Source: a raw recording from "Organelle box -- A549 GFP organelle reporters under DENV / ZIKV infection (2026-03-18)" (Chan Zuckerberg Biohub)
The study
Live human A549 lung adenocarcinoma cells, each well carrying one GFP-tagged organelle marker, were imaged in 3D every 6 h on a spinning-disk confocal in two uninfected wells, a Dengue-infected well and a Zika-infected well. The collection allows organelles to be compared across these conditions over time.

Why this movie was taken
It is one of nine Zika fields (well D2) with this marker; Dengue (C2) and uninfected (A2, B2) fields share its layout and fixed contrast. It was not chosen for what it shows and may be uneventful. Left: GFP-tagged TOMM70, marking the mitochondrial outer membrane, as a maximum projection that may miss part of the cell depth (gamma 0.7; brightest parts can saturate). Right: label-free phase reconstructed from brightfield, one plane. 0.353 µm per pixel. Four frames, at 0, 6, 12 and 18 h after the first; filming began a few hours after virus was added, dose not given. No channel reports which cells are infected. Cells can move, divide or detach unseen between frames. Bleaching, drift and focus are uncorrected.

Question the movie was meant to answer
In a well given Zika virus, do the distribution, shape or brightness of the TOMM70-labelled mitochondria, or the cells' number and appearance in phase, change over 18 h, and if so how?

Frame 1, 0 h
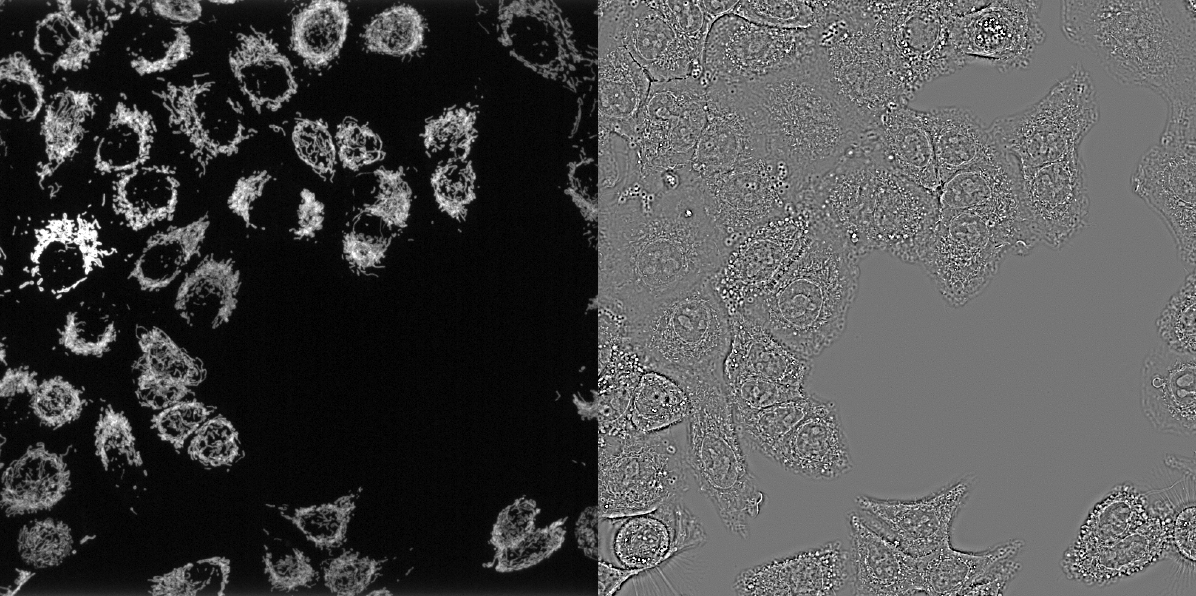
A549 cells are flat, epithelial-like lung carcinoma cells whose mitochondria fuse, divide and travel along microtubules, supplying ATP and hosting the innate antiviral adaptor MAVS. TOMM70 is an import receptor in the outer membrane, so its GFP tag outlines each organelle and reports shape and position, not membrane potential or respiration. In other work, Zika replicates on remodelled perinuclear ER, which contacts mitochondria, and flaviviruses have been reported to elongate or fragment the network depending on virus and cell type. The experiment asks whether such changes, or cell loss, emerge over 18 h.

A few hours after virus addition, the cells look largely healthy: they lie spread in joined patches around open substrate, with nuclei and nucleoli resolved in phase. Their mitochondria gather around the nucleus as rings or one-sided crescents, leaving much of the peripheral cytoplasm sparse. Shape already varies, from long, curving filaments in some cells to short rods in neighbours, so neither form alone can identify infection. One cell is far brighter, with thick-looking rods, probably from higher tagged-protein expression, though saturation exaggerates their width. A rounded cell with fine fibres at its edge, near the lower-left corner of the phase view, may be entering division or detaching. This mixture is the baseline for later comparison, though not a pre-infection one.

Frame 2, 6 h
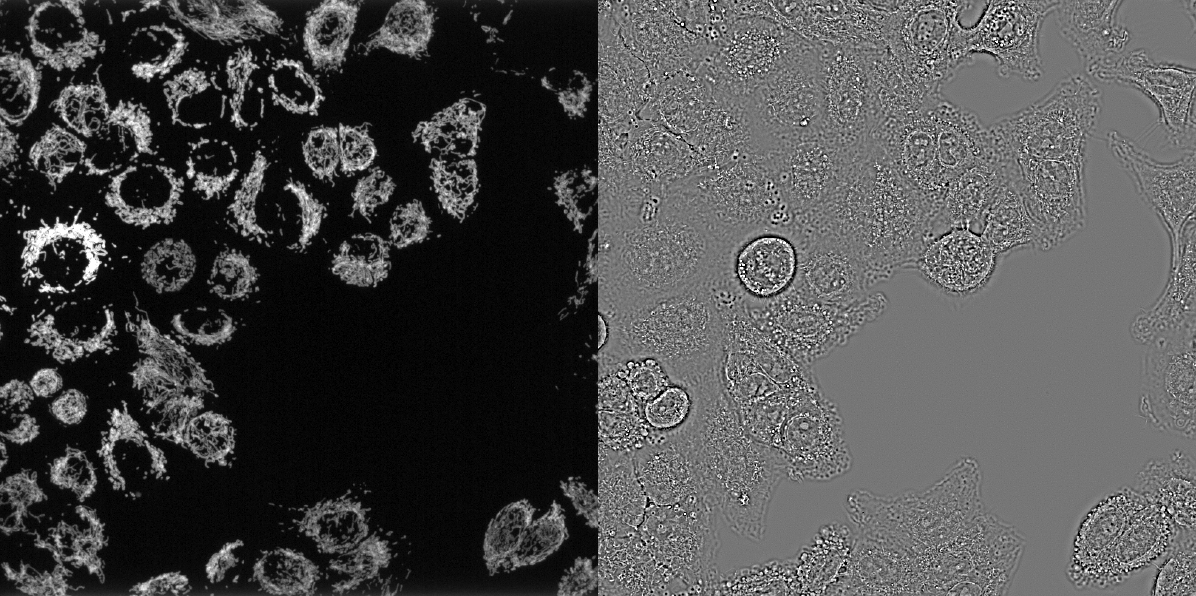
The patches keep migrating, dividing and spreading, with cells now covering about 75% of the field against 70% at 0 h, and no shared shift in mitochondrial shape appears. The brightest cell is still recognisable, and its TOMM70-labelled rods now wrap the nucleus more evenly, showing how far one network can rearrange in 6 h. Long filaments still coexist with perinuclear rings of short rods, so neither elongation nor fragmentation dominates; a pair of cells at the right free edge of the upper patch holds especially long, connected filaments.

Inside the left patch, a cell has rounded up with a sharp phase rim, and short, dimmer mitochondria are scattered through its whole volume. This fits mitosis, when in other cells CDK1 activates the fission protein DRP1 and spreads mitochondria for inheritance; chromosomes are not clearly resolved, so early detachment remains possible. At the lower edge of the upper patch a second cell bulges upward but keeps a dense, filamentous network, and beside it two cells lie where one did before, probably daughters. Two small round cells near the left edge, one bordered by vesicles, could be recent daughters or stressed cells. The earlier rounded cell is no longer evident, its fate unseen. Along the right edge, cells have become narrower with thin processes, probably through migration. None of this specifically indicates Zika.

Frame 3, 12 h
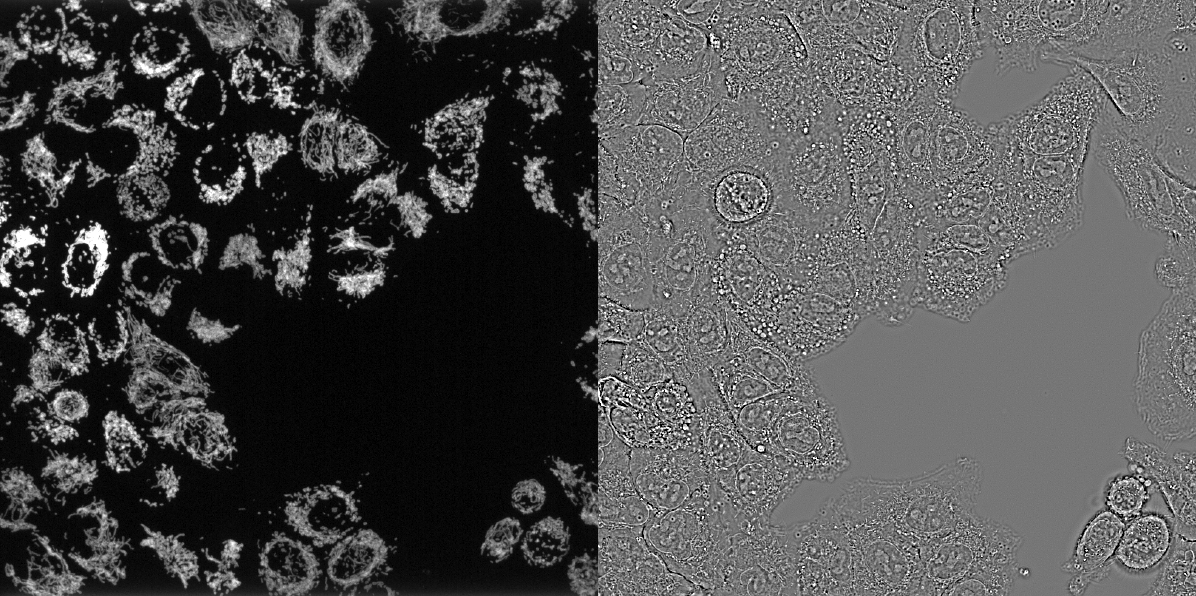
The population keeps dividing and spreading while mitochondria shorten in many of its cells. The clearest case is the pair at the right free edge of the upper patch: the same two cells held long, connected filaments at 6 h and now hold separate rods and beads, the mean traced length of their mitochondrial pieces roughly halving. Several flat cells in the left patch and the migrating cells along the right edge also carry beads, some outlined by TOMM70 as wide hollow rings, as if swollen. Filamentous neighbours persist, so the change is made cell by cell. Fission, reduced fusion or swelling could produce it; infection, metabolic stress or crowding could drive it, although the free-edge cells are not crowded.

Two neighbouring cells now carry the exceptionally bright TOMM70 signal where one did before, so that cell probably divided and passed its high tagged-protein load to both daughters. The rounded cell from 6 h is gone, and two adjacent flat cells near its place could be its daughters, supporting mitosis. The cell that bulged at the upper patch's edge has given way to two stacked cells, another probable division. A newly rounded cell has scattered short mitochondria with a dark band between them, perhaps excluded by a chromosome plate.

The left and lower patches, which already touched at 6 h, have nearly closed the gap between them. The lower-right group has rounded into three cells, through division or loosening adhesion. Any viral effect remains patchy and unproven.

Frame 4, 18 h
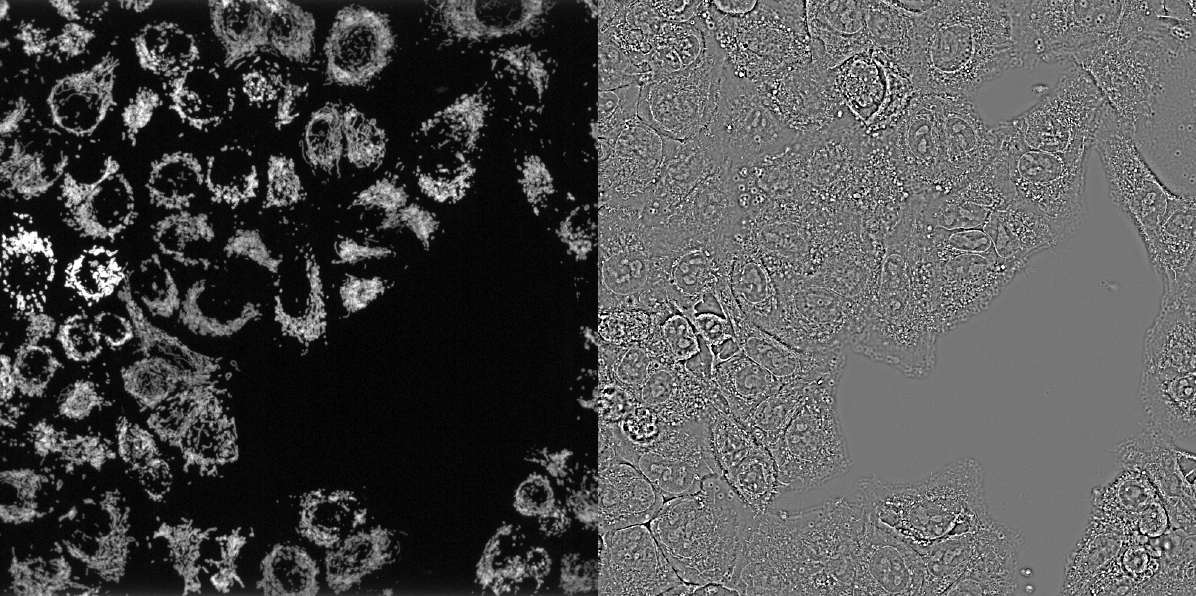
The population is still dividing and spreading at 18 h, covering about 83% of the field, while short, separate mitochondria stay common in the left patch, in the pair at the right free edge, along the right edge and now in the lower-right group. The fragmentation is therefore lasting in the cells that can be followed, and lies both inside the patch and at its border. The rounded cell from 12 h is gone, and two flat cells of similar TOMM70 brightness lie near its place, probably its daughters. Farther down, two neighbouring cells already present at 12 h have contracted, with compact mitochondrial rings and bright phase rims.

The lower-right group has only partly flattened: a granular sheet has spread again, but small round cells remain on it, one with a thick rim and vesicles, and mitochondria there are broken into dots. Some of its rounding was reversible; the rest could be recent division or dying.

Both exceptionally bright cells hold more separate pieces, especially the left one, where bead-like mitochondria are dispersed around the nucleus. High tagged-TOMM70 expression could itself disturb them. Long filaments persist in cells at the lower-left free edge, with a few small mitochondrial loops, and in one adjacent pair of the upper patch, so fragmentation is not field-wide.

In phase, a few cells look contracted, including two shrunken, coarse-textured bodies at the left edge, perhaps stressed or dying, but no broad cell loss appears. Zika could contribute; crowding and culture ageing could too.

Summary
A549 mitochondria form a network continually reshaped by fusion, fission and microtubule transport; TOMM70 reports its outline, not its respiration. At 0 h, filaments and short rods already coexisted in neighbouring cells, mostly gathered around the nucleus. By 6 h the patches were spreading, one cell had probably divided, and two had rounded, one with scattered, short mitochondria, consistent with mitosis. By 12 h probable daughters stood in their places, two exceptionally bright cells stood where one had been, and another cell had rounded up. Mitochondria had shortened in many flat cells: the same pair at the right free edge went from long connected filaments to beads between 6 and 12 h, and cells in the left patch and along the right edge held beads, some like swollen rings. This persisted at 18 h and then included the lower-right group, while cells at the lower-left free edge and one adjacent pair kept long filaments. The lower-right group rounded at 12 h and had only partly spread by 18 h, with small round cells remaining. A few cells looked contracted, but proliferation and spreading, from about 70% to 83% of the field covered, outweighed visible loss.

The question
Partly. Mitochondria became shorter and more bead-like in many but not all cells, mainly from 12 h; perinuclear arrangements and some filamentous networks persisted. Mean TOMM70 brightness within labelled areas stayed within about 5%. In phase, patches expanded and probable divisions occurred throughout, without broad death. Compared with controls, the change is a matter of degree: from 0 to 18 h the number of separate mitochondrial pieces per labelled area rose about 30–50% in this and two other Zika fields, but also about 5–25% in three uninfected fields from two wells. Uninfected cells also round, divide, spread, become granular and include very bright and bead-filled examples. A modest Zika-associated excess is therefore possible, in line with fragmentation reported in retinal pigment epithelial (PMC7381349) and glioblastoma cells (PMC7785723), though elongation was reported in Huh7 cells. With one Zika well, fields that may overlap, and infection unmarked, it cannot be attributed to the virus; replicate wells and an infection marker are needed.

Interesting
1. The exceptionally bright TOMM70 lineage becomes more fragmented by 18 h. Excess tagged receptor might disturb mitochondria, though neighbours of ordinary brightness also shorten. Low confidence; compare expression with fragment length in uninfected cells, and check with endogenous TOMM20 staining.

2. Fragmentation is cell-specific and does not follow position: the pair at the right free edge changes from filaments to beads within 6 h, while cells at the lower-left free edge keep filaments. Crowding alone therefore explains it poorly; patchy infection or cell-intrinsic stress could. The change is convincing, its cause uncertain; map shape against viral envelope staining, with and without infection.

3. Two adjacent cells in the upper patch keep similar, filamentous networks facing each other through 18 h, while neighbours fragment. A phase boundary separates them at 0 h, so they are probably two cells, perhaps sisters sharing an inherited state, although later frames resemble one binucleate cell. Low to moderate confidence; frequent imaging with membrane and nuclear markers would separate these, and sister pairs could be compared with unrelated neighbours.

